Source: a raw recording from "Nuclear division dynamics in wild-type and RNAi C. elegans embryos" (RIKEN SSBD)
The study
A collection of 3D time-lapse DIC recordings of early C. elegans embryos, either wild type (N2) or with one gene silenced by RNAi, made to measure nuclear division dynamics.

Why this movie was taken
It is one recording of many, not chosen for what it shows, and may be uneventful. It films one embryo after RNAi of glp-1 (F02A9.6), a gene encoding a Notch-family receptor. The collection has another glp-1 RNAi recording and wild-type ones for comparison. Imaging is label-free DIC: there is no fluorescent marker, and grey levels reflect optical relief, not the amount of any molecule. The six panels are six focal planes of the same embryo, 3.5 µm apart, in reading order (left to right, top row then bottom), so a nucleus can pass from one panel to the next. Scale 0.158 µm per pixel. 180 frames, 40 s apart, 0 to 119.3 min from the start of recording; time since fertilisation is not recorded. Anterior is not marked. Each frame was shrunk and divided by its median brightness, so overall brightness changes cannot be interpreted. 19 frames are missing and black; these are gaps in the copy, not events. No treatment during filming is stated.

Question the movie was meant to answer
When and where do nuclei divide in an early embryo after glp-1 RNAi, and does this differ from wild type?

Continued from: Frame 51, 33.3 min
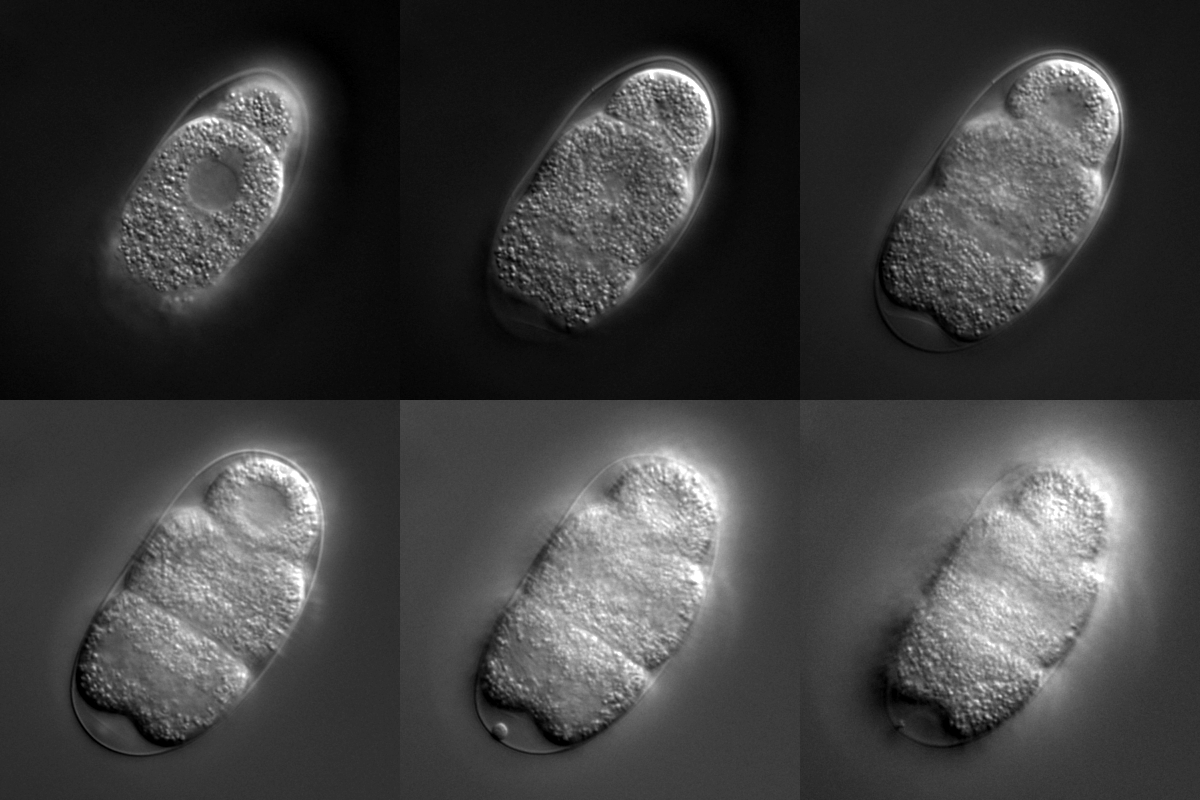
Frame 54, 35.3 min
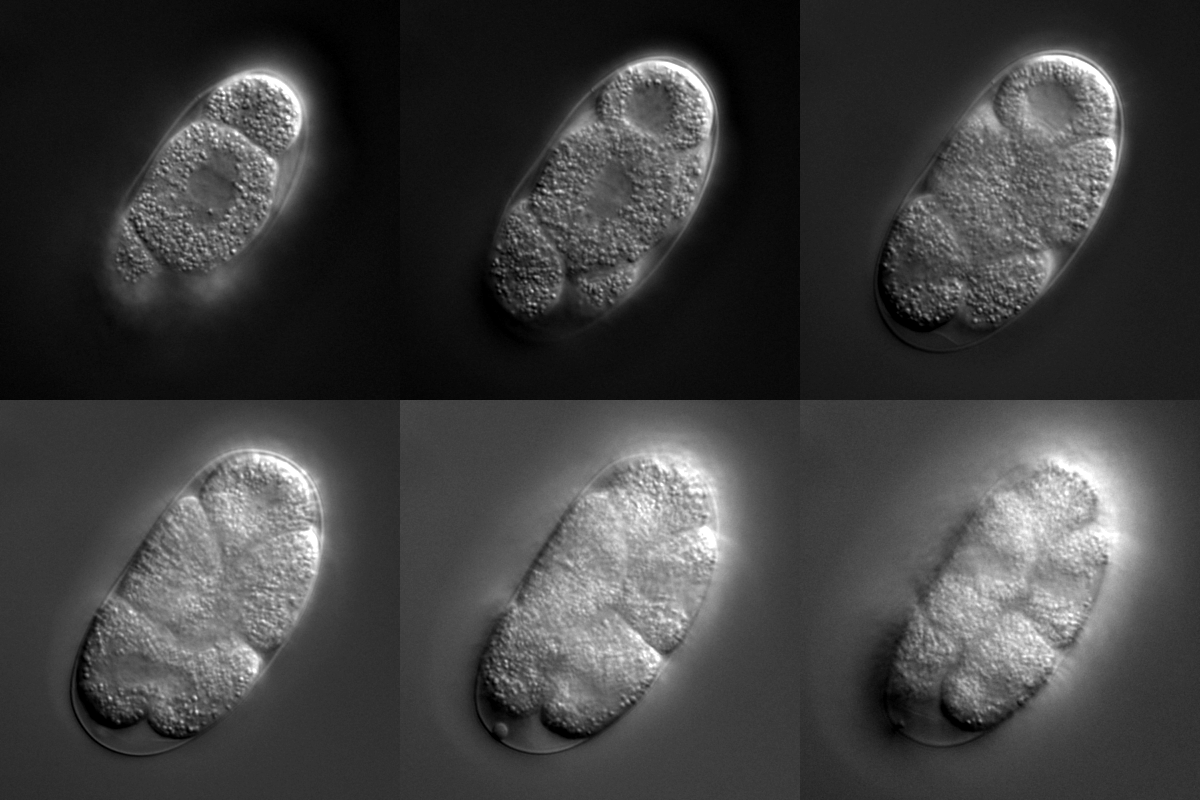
The embryo is becoming six-celled as ABa and ABp both cleave across the long axis, with EMS following into mitosis. ABa's anterior notch is now a deep cleft separating two rounded lobes. ABp lags slightly: its cleft, starting beside P2, is clear by 34.7 min and extends between two daughters by 35.3. DIC cannot establish whether abscission is complete. The ABa daughters lie at unequal depths, one reaching further ventrally beside EMS and the other sharper in the deepest plane. This may reflect the actomyosin-driven skew that sets left–right asymmetry in wild type, but the handedness of the view is unknown.

EMS has rounded up and drawn back from the anterior as the ABa daughters advance around it, probably through mitotic cortical tension. Its nuclear outline becomes blurred and irregular, suggesting envelope breakdown is under way. P2's nucleus stays smooth, so the AB–EMS–P2 order looks normal. The two AB sisters still divide nearly together, giving no sign of glp-1 loss.

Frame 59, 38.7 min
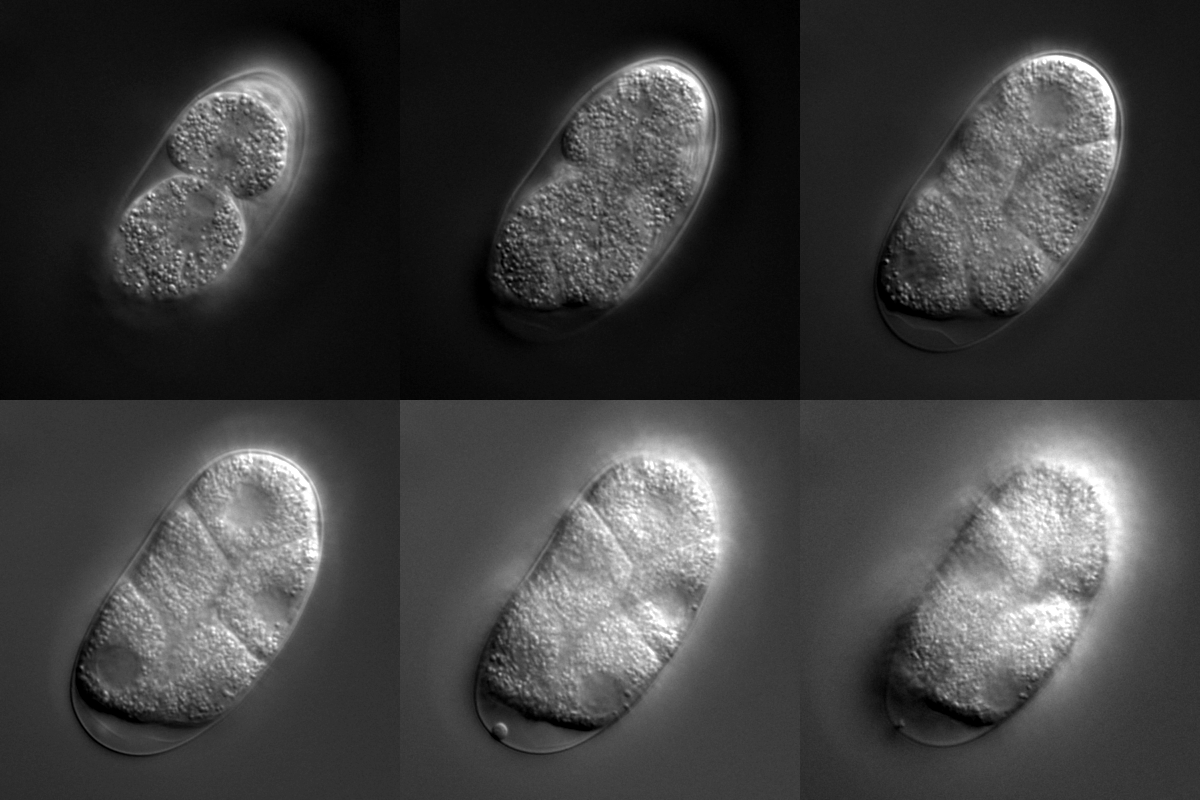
The embryo is reaching the seven-cell stage as EMS divides along the long axis into probable MS anteriorly and E beside P2. EMS's clear central zone became an elongated spindle region by 36.7 min, the cell narrowed at its waist by 37.3, and two rounded daughters meet at a narrow junction by 38.7. MS looks slightly larger than E, though they are tilted in depth.

In wild type, Wnt and MES-1/SRC-1 signalling from P2 aligns this spindle and specifies E. The orientation fits intact signalling, which does not require GLP-1, but shell confinement could contribute and does not reveal fate.

P2 keeps its nucleus, so it remains last. The nucleus has moved from the second and third planes into the third to fifth, probably because E's expansion pushes P2 dorsally. AB daughters have rebuilt nuclei and flattened together, closing the anterior cleft. MS now lies ventral to ABa's descendants, where its later GLP-1-dependent signal would normally act. Division order still looks normal.

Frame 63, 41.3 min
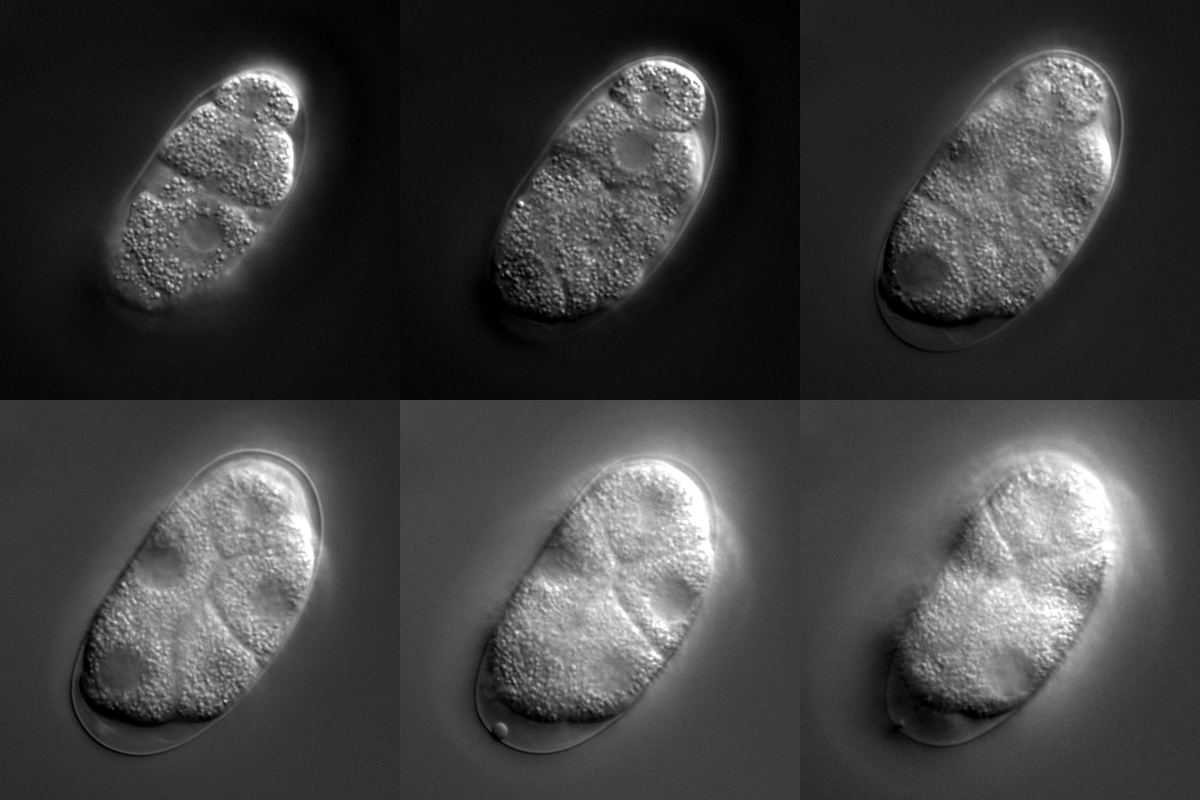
The embryo is becoming eight-celled as P2, the last founder cell to divide, cleaves into a small probable P3 and a larger probable C. P2's smooth nuclear outline became irregular by 40.0 min, suggesting envelope breakdown, and by 40.7 a lobe was pushing into the shallow, ventral planes. By 41.3 a furrow sets off that lobe beside E, with a small clear region that may be a re-forming nucleus, while C occupies the deeper planes. Abscission cannot be confirmed.

The germline daughter's size and its ventral position against E fit wild type, where MES-1/SRC-1 signalling helps orient P2's polarity. P2's furrow trails EMS's by roughly 3–4 min, so the normal order holds.

MS and E have flattened their deep cleft into a straight contact and rebuilt distinct nuclei. The four AB descendants show nuclei at different depths, probably in interphase. MS still lies ventral to ABa's descendants, but whether they can receive its later signal through GLP-1 remains untested by this geometry.

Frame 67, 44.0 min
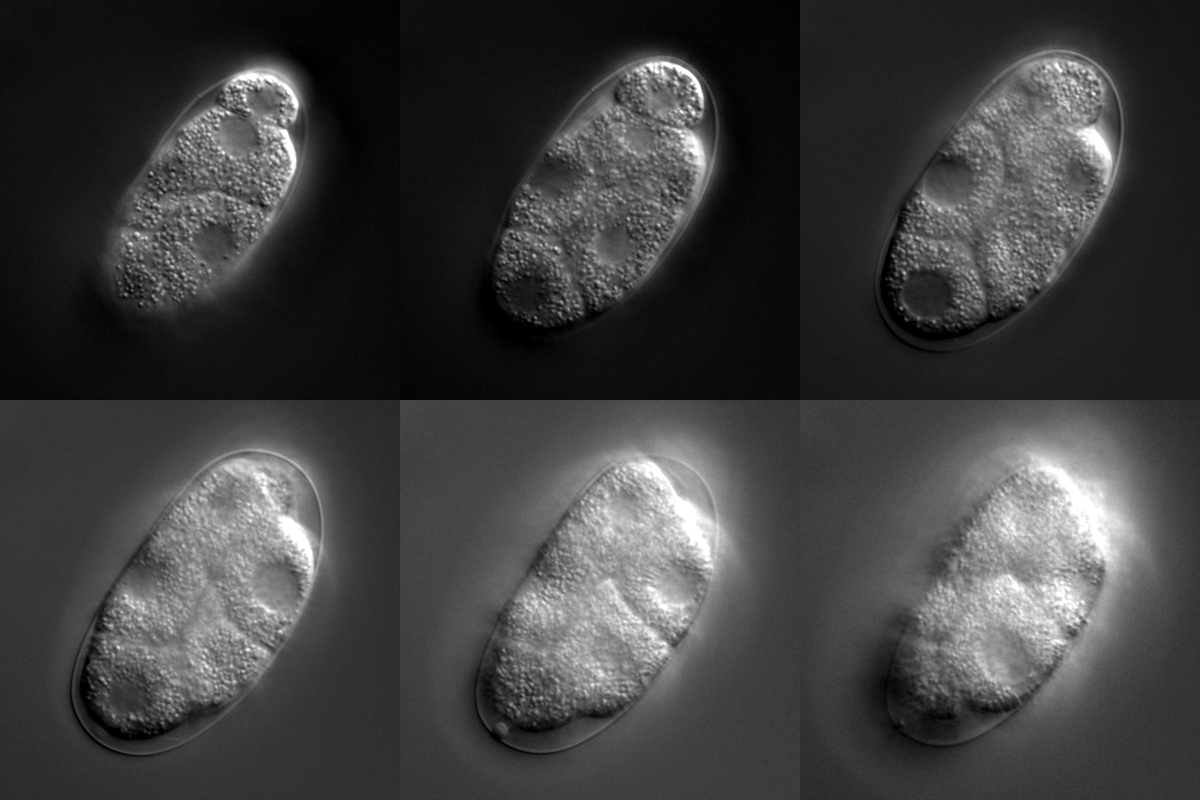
The embryo has settled into an eight-cell interphase after P2's division. P3 is now a rounded cell with a distinct small nucleus in the two most ventral planes. C lies dorsally, and its nucleus is only faintly visible there. The angular contacts C made with the AB cells in the deepest plane have been lost since about 42.7 min, and C's posterior flank has drawn back from the eggshell. C is probably spreading forward over the AB descendants as mitotic cortical tension falls.

E's nucleus has moved ventrally toward P3, until by 44.0 min it sits against their contact. Microtubule pulling could do this, but shifting by crowded neighbours is equally possible.

The four AB nuclei remain smooth. The two on one flank have become larger and clearer in the third plane, fitting interphase growth plus some ventral movement of their cells. MS still underlies ABa's descendants. No AB cell has visibly entered mitosis, so the interval shows neither lost synchrony nor any other glp-1 effect.

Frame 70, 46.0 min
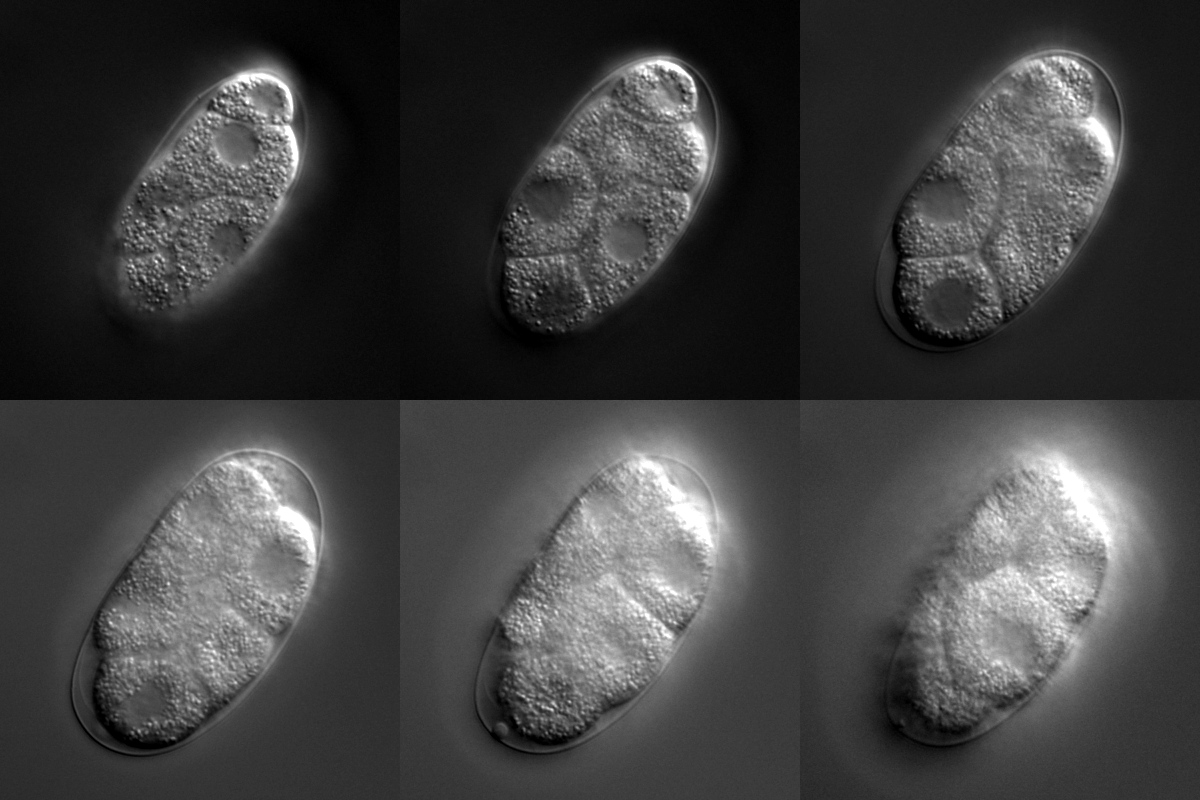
The four AB descendants are still preparing for their next division, while tightening their packing around MS. The two on one flank have slid further ventrally: their nuclei are now crisp in the second plane, and by 45.3 min a straight contact between them cuts across that plane. The anterior one now reaches the shallowest plane, bounding the front of MS. The fourth, dorsal cell has gained a sharper, rounded border against its neighbour in the deepest plane. This fits rising cortical tension before mitosis, but continued settling after the last division could look the same.

All four AB nuclei still appear intact, nearly 13 min after ABa began to furrow, whereas AB's furrow-to-furrow interval was about 13 min. This cycle is therefore longer, as is normal in wild-type AB cells. E, MS and P3 also remain in interphase or early prophase.

More than one AB cell appears to border MS. Contact is needed for MS's GLP-1-dependent signal, but not proof of it. No RNAi effect is visible.

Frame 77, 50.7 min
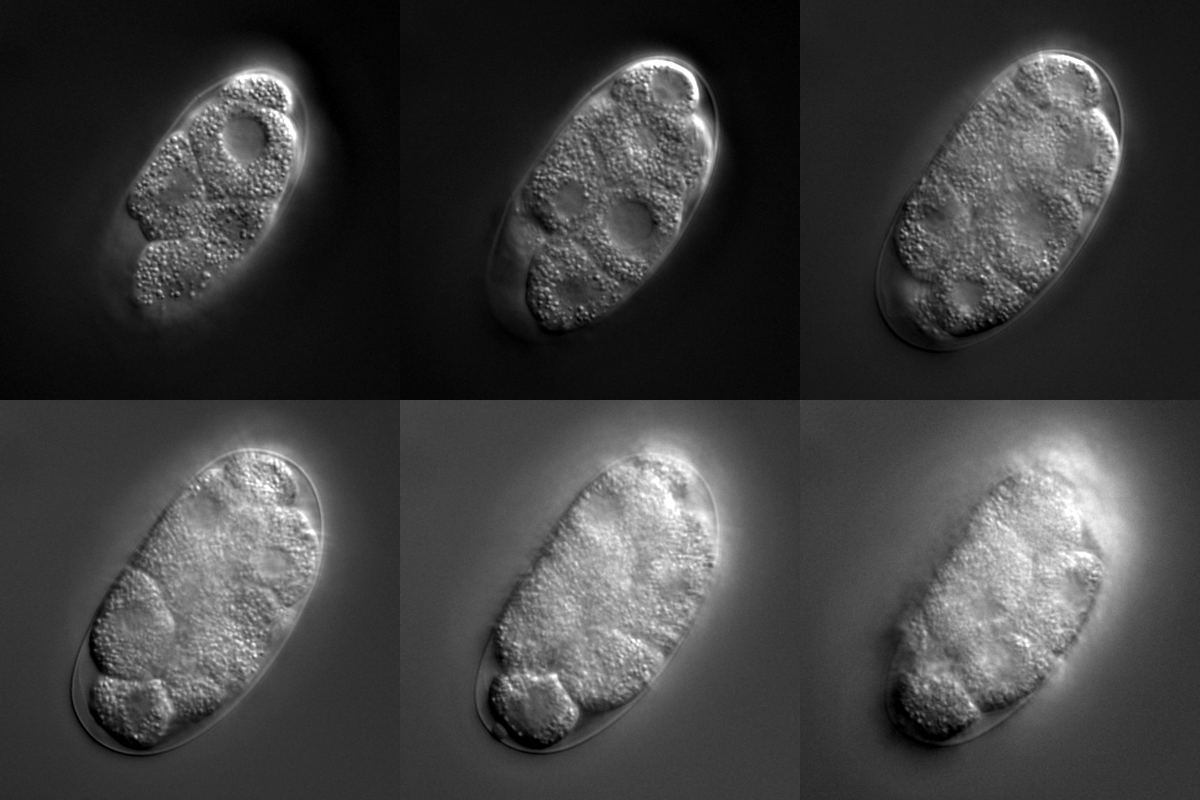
The AB lineage has completed its next round, taking the embryo to about twelve cells and the stage at which MS normally signals through GLP-1. The four AB nuclei were still visible at 46.7 min, blurred at 47.3 and largely lost by 48.0, consistent with near-synchronous envelope breakdown. By 49.3 min clefts separate daughters, and by 50.7 small new nuclei are appearing. The furrows come roughly 15 min after the previous AB round.

The anterior cell and its flank neighbour each leave one daughter ventrally and another, rounder one in deeper planes, so these divisions ran partly dorsoventrally. The dorsal daughters are harder to count. MS, E, P3 and probably C keep intact nuclei, with E's larger and crisper, fitting interphase growth in slower lineages. P3's nucleus has shifted dorsally.

In wild type, MS now induces ABalp and ABara toward pharyngeal fates. AB daughters do border MS here, so glp-1 loss would block reception rather than contact. Division timing and order still look ordinary.

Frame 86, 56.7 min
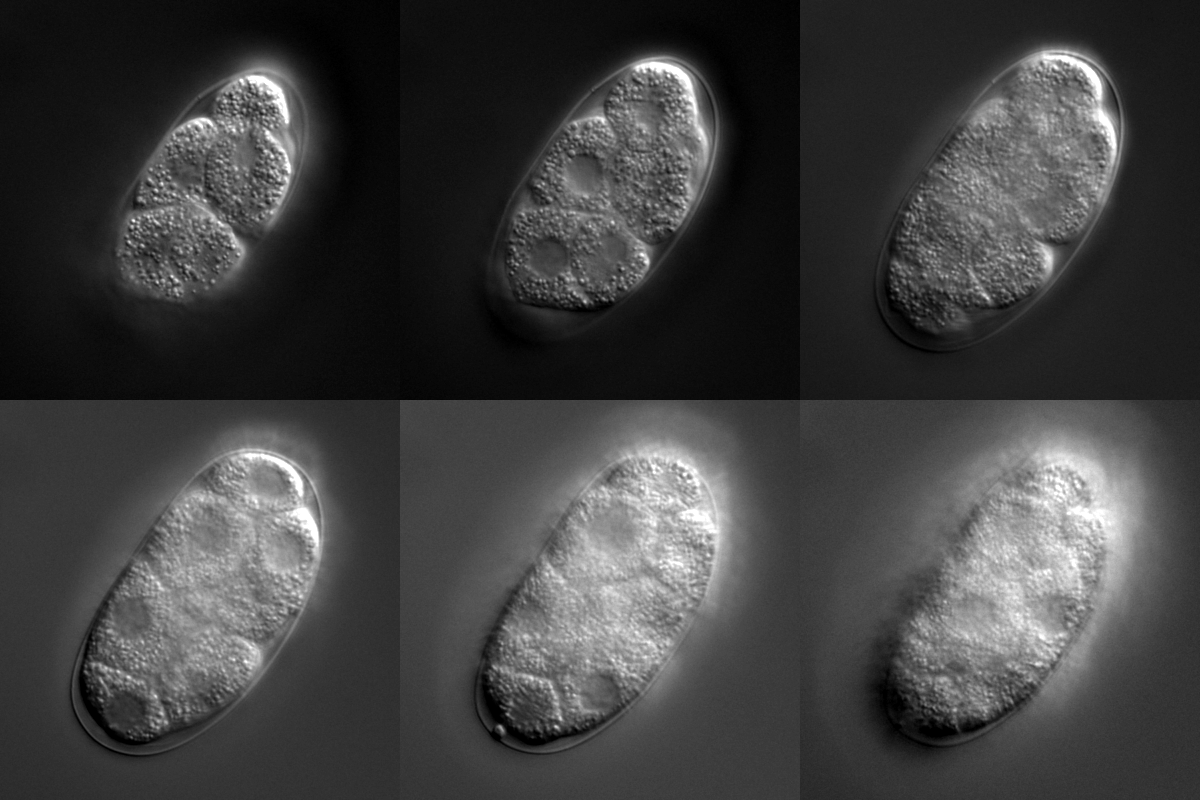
The embryo is now dividing its slower EMS descendants, with MS slightly ahead of the gut founder E. MS's nuclear outline was intact at 52.7 min and replaced by a clear, unbounded spindle region by 54.7. By 56.0 a cleft indents the MS territory and a new nucleus lies further anteriorly, probably a daughter's.

E's nucleus was large and crisp until 52.7 min and irregular but still present at 54.7. By 56.0 an elongated cell held a stretched, granule-poor spindle zone, and by 56.7 a furrow separates a posterior from an anterior lobe, probably Ep and Ea. E has therefore divided along the long axis about 19 min after EMS furrowed, longer than the last AB cycle of 15, as expected in wild type.

P3 keeps its nucleus, now clearest in the fourth plane, perhaps because E's lengthening pushed it dorsally. C's dorsal nucleus is also still intact. AB daughters have enlarged their nuclei and flattened together, closing the anterior gaps. MS and E timing does not require GLP-1, so this order is uninformative about the knockdown.

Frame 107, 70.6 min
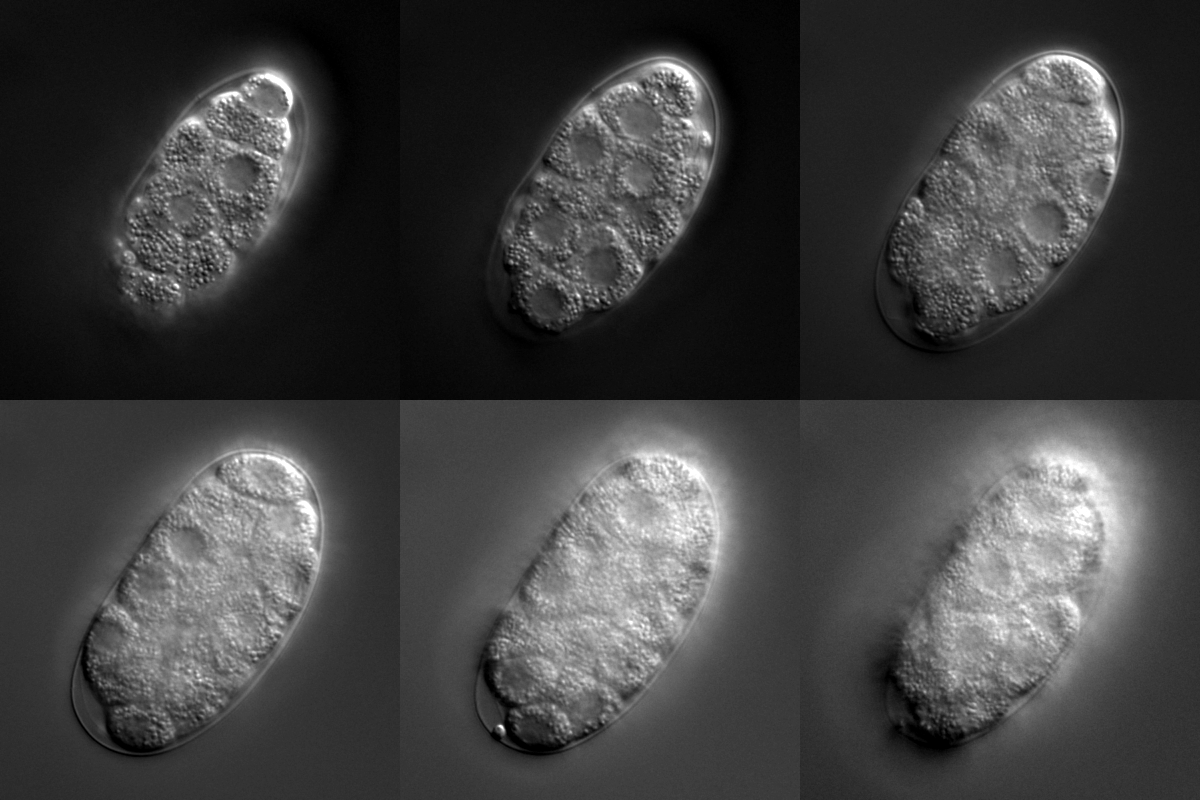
The embryo has grown to probably about two dozen cells as C, the AB cells and P3 divide in turn. C, on the posterior dorsal side, lost its nucleus by 59.3 min, rounded up and probably cleaved at about 61 min, some 4 min after E. The AB nuclei swelled until 64.0 min, with a large, crisp one in the deepest plane, and most were gone by 66.0. Clefts divide these cells from 66.7 min, and small nuclei are now re-forming. The furrows come about 18–19 min after the previous AB round, against roughly 13 and 15 before; in wild type, too, division intervals lengthen with each generation as cells shrink (PMC4309120).

P3 followed at almost the same time. Its nucleus was still visible at 66.0 min, and by 67.3 a small lobe was set off ventrally at the posterior tip; that lobe and a sister in the fourth plane have since rebuilt nuclei, probably P4 and D.

The EMS granddaughters kept their nuclei through this wave. Ea and Ep are probably the large pair in the two most ventral planes of the posterior half, and MSa and MSp the pair along one flank in the second and third planes. AB synchrony persists without an obvious glp-1 effect; altered fates would be invisible here.

